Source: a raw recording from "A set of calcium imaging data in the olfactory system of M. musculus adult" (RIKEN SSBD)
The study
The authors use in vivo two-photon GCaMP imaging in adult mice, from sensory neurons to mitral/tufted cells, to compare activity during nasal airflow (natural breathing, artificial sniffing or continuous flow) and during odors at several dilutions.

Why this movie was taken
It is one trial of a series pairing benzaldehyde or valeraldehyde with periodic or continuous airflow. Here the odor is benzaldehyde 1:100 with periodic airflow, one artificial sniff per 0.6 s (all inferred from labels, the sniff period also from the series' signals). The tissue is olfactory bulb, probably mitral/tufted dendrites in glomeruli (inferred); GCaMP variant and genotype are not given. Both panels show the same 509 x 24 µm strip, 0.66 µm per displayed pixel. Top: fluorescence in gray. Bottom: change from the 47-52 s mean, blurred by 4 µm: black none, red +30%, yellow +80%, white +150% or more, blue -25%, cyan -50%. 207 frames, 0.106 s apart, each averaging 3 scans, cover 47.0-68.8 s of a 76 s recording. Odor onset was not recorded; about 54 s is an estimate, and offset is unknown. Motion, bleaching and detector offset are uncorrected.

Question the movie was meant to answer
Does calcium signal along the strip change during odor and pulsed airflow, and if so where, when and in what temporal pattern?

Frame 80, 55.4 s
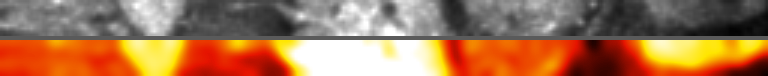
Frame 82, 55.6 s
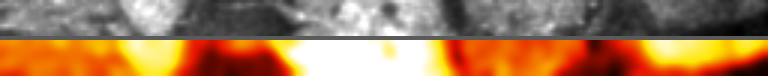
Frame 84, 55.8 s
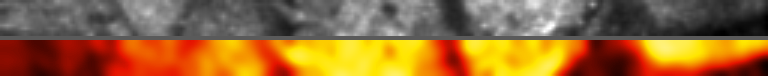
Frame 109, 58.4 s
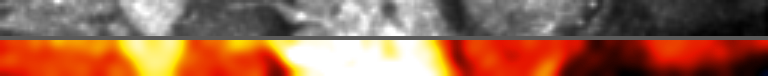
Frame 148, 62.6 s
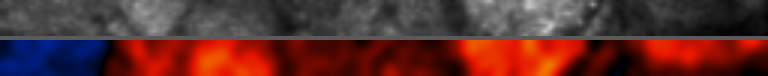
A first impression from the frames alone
One glomerulus-like unit surges at the end of the odor response, before its neighbours' missed pulse was due. Frames: the unit's late-phase peak jumps from about 85-90% near 60.0 s to about 130% by 60.7 s, then falls to about 40% by 61.2 s. The middle and lobe gave an undiminished pulse at 60.3 s and missed the one due near 60.9 s. The surge is therefore already high before the neighbours fail to fire, so release from inhibition caused by that missed pulse can prolong it but cannot start it. Inference: the trigger may be odor leaving during the late part of the sniff, a valve-related airflow change, or recovery from inhibition that had decayed since 60.3 s. The notes say it recurs in a second trial. Mitral/tufted offset responses are known elsewhere, but a surge confined to one unit and ahead of the missed pulse deserves attention.

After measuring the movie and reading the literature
One glomerulus switches sniff phase as odor ends
In both recordings of one spot in a mouse's smell-processing center, a small region that pulsed out of step with its neighbours during an odor gave a taller, about 1.5 times longer pulse as the response ended and afterwards pulsed nearly in step with one of them; why is untested.

First, what failed or could not be tested. The claim that this unit surges before its neighbours' missed pulse is established in neither trial. When each phase of the sniff is predicted from preceding cycles, the unit follows prediction to 60.58 s in the main movie and 60.64 s in trial 27; it is clearly above it at 60.70 s, when the next rise of middle and lobe is clearly missing. The small lead in main (t 4.1 at 60.64 s) is no larger than a placebo gives (4.5). No valve, odor or airflow trace, blank switch or inhibition block exists, so cause is untested.

What is seen, in 2 of 2 trials: during the odor most of the strip's left half pulses early in the sniff, and this unit rises as the lobe and middle fall (114° against the lobe's 286°; 101° against 270°). At the end it reaches 1.31 after 0.87 in main, but only 0.96 after 0.85 in trial 27. The pulse lasts 0.455 and 0.435 s at half height, against about 0.29 s before. All five sub-bins of the unit show it, gray pixels agree, and the tissue is still. Averaging three scans and blurring 4 µm limit timing and edges, but cannot create a rise where the neighbours fall.

Afterwards the unit pulses near the lobe's phase (286° and 272°), and its signal above prediction peaks at one-sniff intervals starting near 60.9 s. I read the surge as the last late pulse running into a first early one. This is not secure: two peaks are not resolved, the second slope maximum is weak in trial 27 and slightly early, and the first excess in main is bigger than the later ones, so a late pulse that simply was not cut short remains a strong rival. Nor is it a 'return': before odor the unit was early-phase in main only; in trial 27 its rhythm was tiny and late.

The right-middle region does not skip a cycle, so the 60.9 s sniff probably occurred, although its interval stretched slightly and a weaker or delayed flow pulse is possible. That region is late-phase too and hardly surges, so lateness alone is not enough. Release from inhibition by neighbours or at the sensory neurons cannot be told apart.

The nearest opened paper, PMC13066794, reports glomerular OFF responses anticorrelated with odor responses and suggests released inhibition. What is left is sub-sniff timing in one unit, two trials. The likely source paper could not be read.

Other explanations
1. An untruncated late pulse with no fresh early pulse. For: one broad hump, second slope maximum slightly too early for the grid. Against: excess peaks fall one sniff apart. About 30%; hard to separate from the best explanation.
2. Surge starts before the missed pulse (first reader). For: main t 4.1 at 60.64 s. Against: no lead in 27, and placebo reaches 4.5. About 7%.
3. Airflow skipped or changed at the valve switch. For: middle and lobe skip or lose one pulse; the right-middle interval stretches to 0.66 s (main) and 0.63 s (27), and it dips below prediction at 60.94 s in main (t -2.7). Against: right-middle does not skip a cycle (60.61, 61.27, 61.83; 60.62, 61.25, 61.84). A full skip is unlikely, a weaker or delayed flow pulse possible. About 15%, can coexist.
4. Receptor-neuron rebound or release from odor inhibition: fits equally well, untested. About 25%, overlaps with the best explanation.
5. Bleed-through, motion or clipping. For: averaging and blur could mix edges. Against: neighbours are silent or falling during the surge; late in the recording the unit's rhythm is 0.02 while the lobe's is 0.30, so lobe bleed is small; shift 0.2 µm or less; gray agrees. Under 3%.
6. Property of all late-phase regions. Against: right-middle 0.76 to 0.83 (main) and 0.31 to 0.32 (27); late-phase bins in 25 and 26 end at about their usual height, though with continuous flow and another field.

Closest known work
Nearest: PMC13066794 (opened in passages). Odor offset evokes mitral/tufted glomerular OFF responses anticorrelated with ON responses in Thy1-GCaMP6f mice; the authors suggest release from odor-evoked inhibition. Same: glomerular dendrite signals, activity after offset, proposed mechanism. Differs: awake mice, 5 s odor; the passages read show no unit changing from late to early sniff phase under artificial sniffs. Left as new: sub-sniff timing of one unit in two trials.
PMC6397952 (opened in passages): some mitral/tufted cells respond to concentration decrements within one sniff. Differs: unit spikes, no phase switch in passages read.
PMC3578271 (opened in passages): juxtaglomerular neurons with OFF responses whose latency follows odor duration. Differs: interneuron cell bodies.
PMC8059884 (opened in passages): inhalation-linked glutamate and calcium signals facilitate, adapt or are suppressed, with little evidence for lateral suppression, which weighs against lateral release here. 
PMC6597857 (opened in passages): artificial inhalation dynamics; no offset surge in passages read.
PMC7335155 (not opened; abstract): antagonism in sensory neurons; supports the peripheral rival.
Iwata 2017: not available.

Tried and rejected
Lead over the missed pulse: trend extrapolation, repeated on gray pixels, with three periods and with placebo ends; not established. Motion, duplicates, clipping and bleed-through: rejected. A fully skipped airflow pulse: not favoured, but a delayed or weaker one remains. A general late-phase rebound: searched in 24-px bins across six movies; the search found the surge in main and 27 and no comparable surge in the other four. Bins flagged at x 600-672 in 25 and 26 are recovery from a negative signal, and one right-middle bin in main rose only 0.60 to 0.67. The offset time first used for movie 25 was late, so values were re-read from peak lists. My earlier 'about twice as long' was unmeasured; measured, it is about 1.5-1.6 times.

